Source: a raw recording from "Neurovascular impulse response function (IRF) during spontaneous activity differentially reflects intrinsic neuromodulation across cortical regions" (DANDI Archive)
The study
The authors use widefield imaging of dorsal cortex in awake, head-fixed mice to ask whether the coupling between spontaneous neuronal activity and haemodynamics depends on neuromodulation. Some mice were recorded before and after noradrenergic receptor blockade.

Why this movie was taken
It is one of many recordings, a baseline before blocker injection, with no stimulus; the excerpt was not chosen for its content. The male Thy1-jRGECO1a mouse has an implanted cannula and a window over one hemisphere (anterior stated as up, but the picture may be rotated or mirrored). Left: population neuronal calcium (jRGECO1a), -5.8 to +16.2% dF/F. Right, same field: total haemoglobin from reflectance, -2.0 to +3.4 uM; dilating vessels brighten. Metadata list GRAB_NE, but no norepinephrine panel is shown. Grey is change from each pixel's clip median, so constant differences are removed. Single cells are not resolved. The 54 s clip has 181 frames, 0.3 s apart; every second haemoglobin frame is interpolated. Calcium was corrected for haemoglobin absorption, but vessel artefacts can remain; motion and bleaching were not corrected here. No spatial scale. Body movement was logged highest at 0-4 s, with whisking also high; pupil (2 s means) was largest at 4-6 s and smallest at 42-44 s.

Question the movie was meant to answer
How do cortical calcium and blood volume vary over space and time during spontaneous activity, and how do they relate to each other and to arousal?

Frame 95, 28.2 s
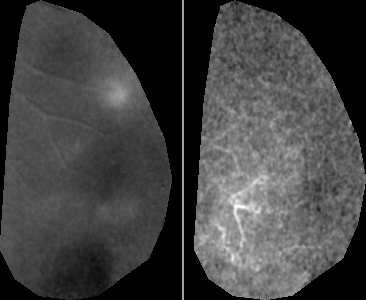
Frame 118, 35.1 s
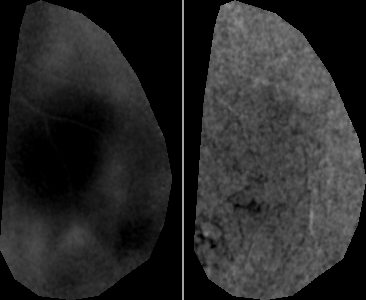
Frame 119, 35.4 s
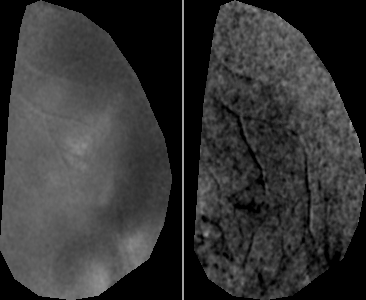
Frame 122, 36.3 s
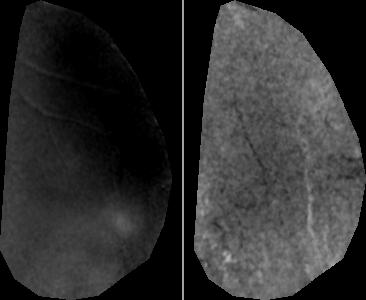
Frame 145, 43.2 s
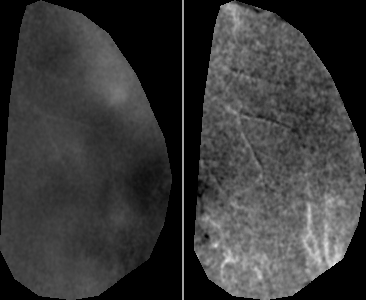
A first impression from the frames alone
Deep silence with areal shape ends in a sharp rebound, then reappears in another territory. Seen: a rounded central territory reaches the calcium display floor at 35.1 s and is above its median 0.3 s later. By 36.3 s frontal and lateral cortex is at the floor, and at 36.9 s the lateral silence has a fairly sharp medial border near the lateral vessel, while small central and medial spots are active. Known: local down-states can occur in awake rodents, but movement was logged at several times in this clip and the pupil was near its median here. Inference: thalamic pauses, inhibition or spreading local down-states could produce it. Sharp edges near a vessel leave a motion or absorption artefact possible for the 36.9 s border, but less so for the rounded central patch.

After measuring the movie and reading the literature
Brief local calcium lulls, common in awake cortex
The calcium signal of one patch of mouse cortex dipped well below its usual level and jumped back within a third of a second, then neighbouring territory dipped too; such dips are no more common than ordinary fluctuation predicts, although this one jump back was unusually large.

Against the finding, first. The dips are not more frequent than ordinary fluctuation: in 6 of 6 movies their number is within or below that of surrogates sharing covariance and pixel values (main 4 real, 3-7 expected). A central dip is not followed by a dip in another territory more than chance in this clip (P 0.14-0.37, 6 dips). Spiking, raw fluorescence and an atlas could not be examined.

Seen. Around 35 s the central territory lost calcium signal over two frames and reached the display floor (-5.8% dF/F or lower) while lateral cortex was still falling; one frame later it was +3.0%. At 36.3 s frontal and lateral cortex was at the floor with posterior cortex at its median, and at 36.9 s the lateral strip was there again. So the pixels bear out the first reader, with corrections: onset is about 0.6 s, and only 1 of 3 silences rebounded sharply. The floor is a scaling choice and hides true depth.

Projection and excerpting. Subtracting clip medians only sets zero. Showing one of three 10 Hz maps could make recovery look more abrupt than it is, or alias a faster rhythm (10-22% of power lies above 1 Hz at three of the sites). It could not create the patches. Vessel-edge energy is ordinary in frames 118 and 122, raised in 124, where motion probably sharpens the border. Haemoglobin changes are too weakly related to give 5-6% dips. The border recurs near the vessel in this clip, less exactly in the mouse's other two.

What remains. The silent central patch is the negative of one often active (Jaccard 0.44-0.79). Dips of this size occur in 5 of 5 other movies. The rebound is the unusual part: its rise, 8.0% over the patch, beats all 200 matched surrogates, and the same test gives P<=0.02 in 3 of 6 movies, 2 of 5 mice, but 0.07-0.22 in three. The event was picked for its rebound and values are uncorrected. Fast indicator rise or sudden burst onset may suffice.

Blockade. More dips at fixed threshold after noradrenergic blockade (47 of 180 frames) reflect larger fluctuation overall; scaled to amplitude there are fewer (4 against 8 and 16). I withdraw any claim about norepinephrine.

Inferred. Best account: the low phase of area-organised spontaneous activity in one awake mouse, then sudden reactivation; mechanism untested. Local silent phases in resting wakefulness are known (PMC5401891; PMC4686423). The record mentions none and the paper was not found. Next: full 10 Hz recordings with raw fluorescence.

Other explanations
1. Neuronal OFF/down state with rebound (thalamic pause, inhibition): about 20%, and overlapping with the best explanation. For: depth, areal shape, sub-second duration, oversized rebound in 3 of 6 movies. Against: dip number is not above surrogate; pupil near median; no electrophysiology.
2. Motion or vessel edge: below 3% for frames 118 and 122. Frame 124 has raised vessel-edge energy, so motion probably sharpens its border, but cannot easily make a broad -5.6% area. The step across the border is also large elsewhere: SD peaks near the vessel in main (1.45 against 0.4-0.8 at x=40-80 and 0.5-0.7 at x=136-152). Against a vessel-locked border: in 858 the maximum is shared between x=96 and 112, and in 860 it lies at x=104. Step versus motion components: r -0.28 and -0.30 for two of three, so a modest motion contribution is not excluded. A functional boundary is inference.
3. Haemoglobin miscorrection: about 3%. Fast HbT changes are small, and step SD in HbT is 0.29 uM, same-frame r=0.16, rising to 0.39 at 0.9-1.8 s lag as expected of a vascular response. Against dismissal: spatial r was -0.69 at frame 119, -0.26 after removing slow HbT; HbT panels of frames 118, 122, 124 are interpolated.
4. Aliasing of a faster rhythm: about 15% for the sharpness. 10-22% of power at central, frontal and lateral sites is above 1 Hz, and only every third 10 Hz map is shown.
5. Undershoot after a large event: unlikely; central was -1.3 to -0.5% in 33.6-34.5 s.

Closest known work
Nearest opened: PMC5401891. Its introduction states that slow waves alternating silence and activity for hundreds of ms occur in resting wakefulness and may be locally restricted. Same: mesoscale, local silent phases. Differs: its own data are voltage imaging from anaesthesia to awakening, counting depolarising waves. Left as new: only an example in widefield jRGECO1a, with a post-dip rise larger than matched surrogates in 3 of 6 clips.
PMC4686423 (opened): thalamic reticular activation gives local slow waves with OFF periods in awake mice. Differs: induced, electrophysiology.
PMC12632314 (opened): induced OFF periods in awake mice; cites that blocking noradrenergic transmission triggers local OFF states in barrel cortex. Our movies do not support a rate effect once amplitude is normalised.
PMC10015011 (opened): more local voltage wave patterns awake than anaesthetised. Differs: wave phase, not silence.
PMC5648115 (opened): Thy1 calcium widefield, 0.4-4 Hz connectivity awake and anaesthetised; passages read describe no single dips.
Not available: PMC6596702, PMC3085007, PMC3928052; leads from memory only.

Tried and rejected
- Dips more numerous than chance: rejected, counts within or below surrogates in all 6 movies after matching value distribution and at or near the Gaussian surrogate range.
- Noradrenergic blockade raises dip rate (my earlier reading): withdrawn. At fixed -4%, 47 of 180 frames against 4 of 160 and 21 of 180, but with thresholds scaled to each movie's spread 4 against 8 and 16; the rise is amplitude alone, and the surrogate expects 42-53.
- Rebound as a rule after silence: rejected. Next-frame mean above 0 in 1/4, 5/21, 10/47 frames of main, 858, 860; above +2% in 1/4, 0/21, 3/47.
- A fixed sequence from central to lateral or frontal silence: not established.
- Reaching display black as a special event: rejected.
- Whole-field calcium/HbT leakage: frame-difference r=0.03.
- Motion as the cause of broad silences: components versus silent area r -0.02 to 0.16.
Limits: vessel tracing failed in some rows; rebound P values are uncorrected over 6 movies and the main event was chosen for its rebound.

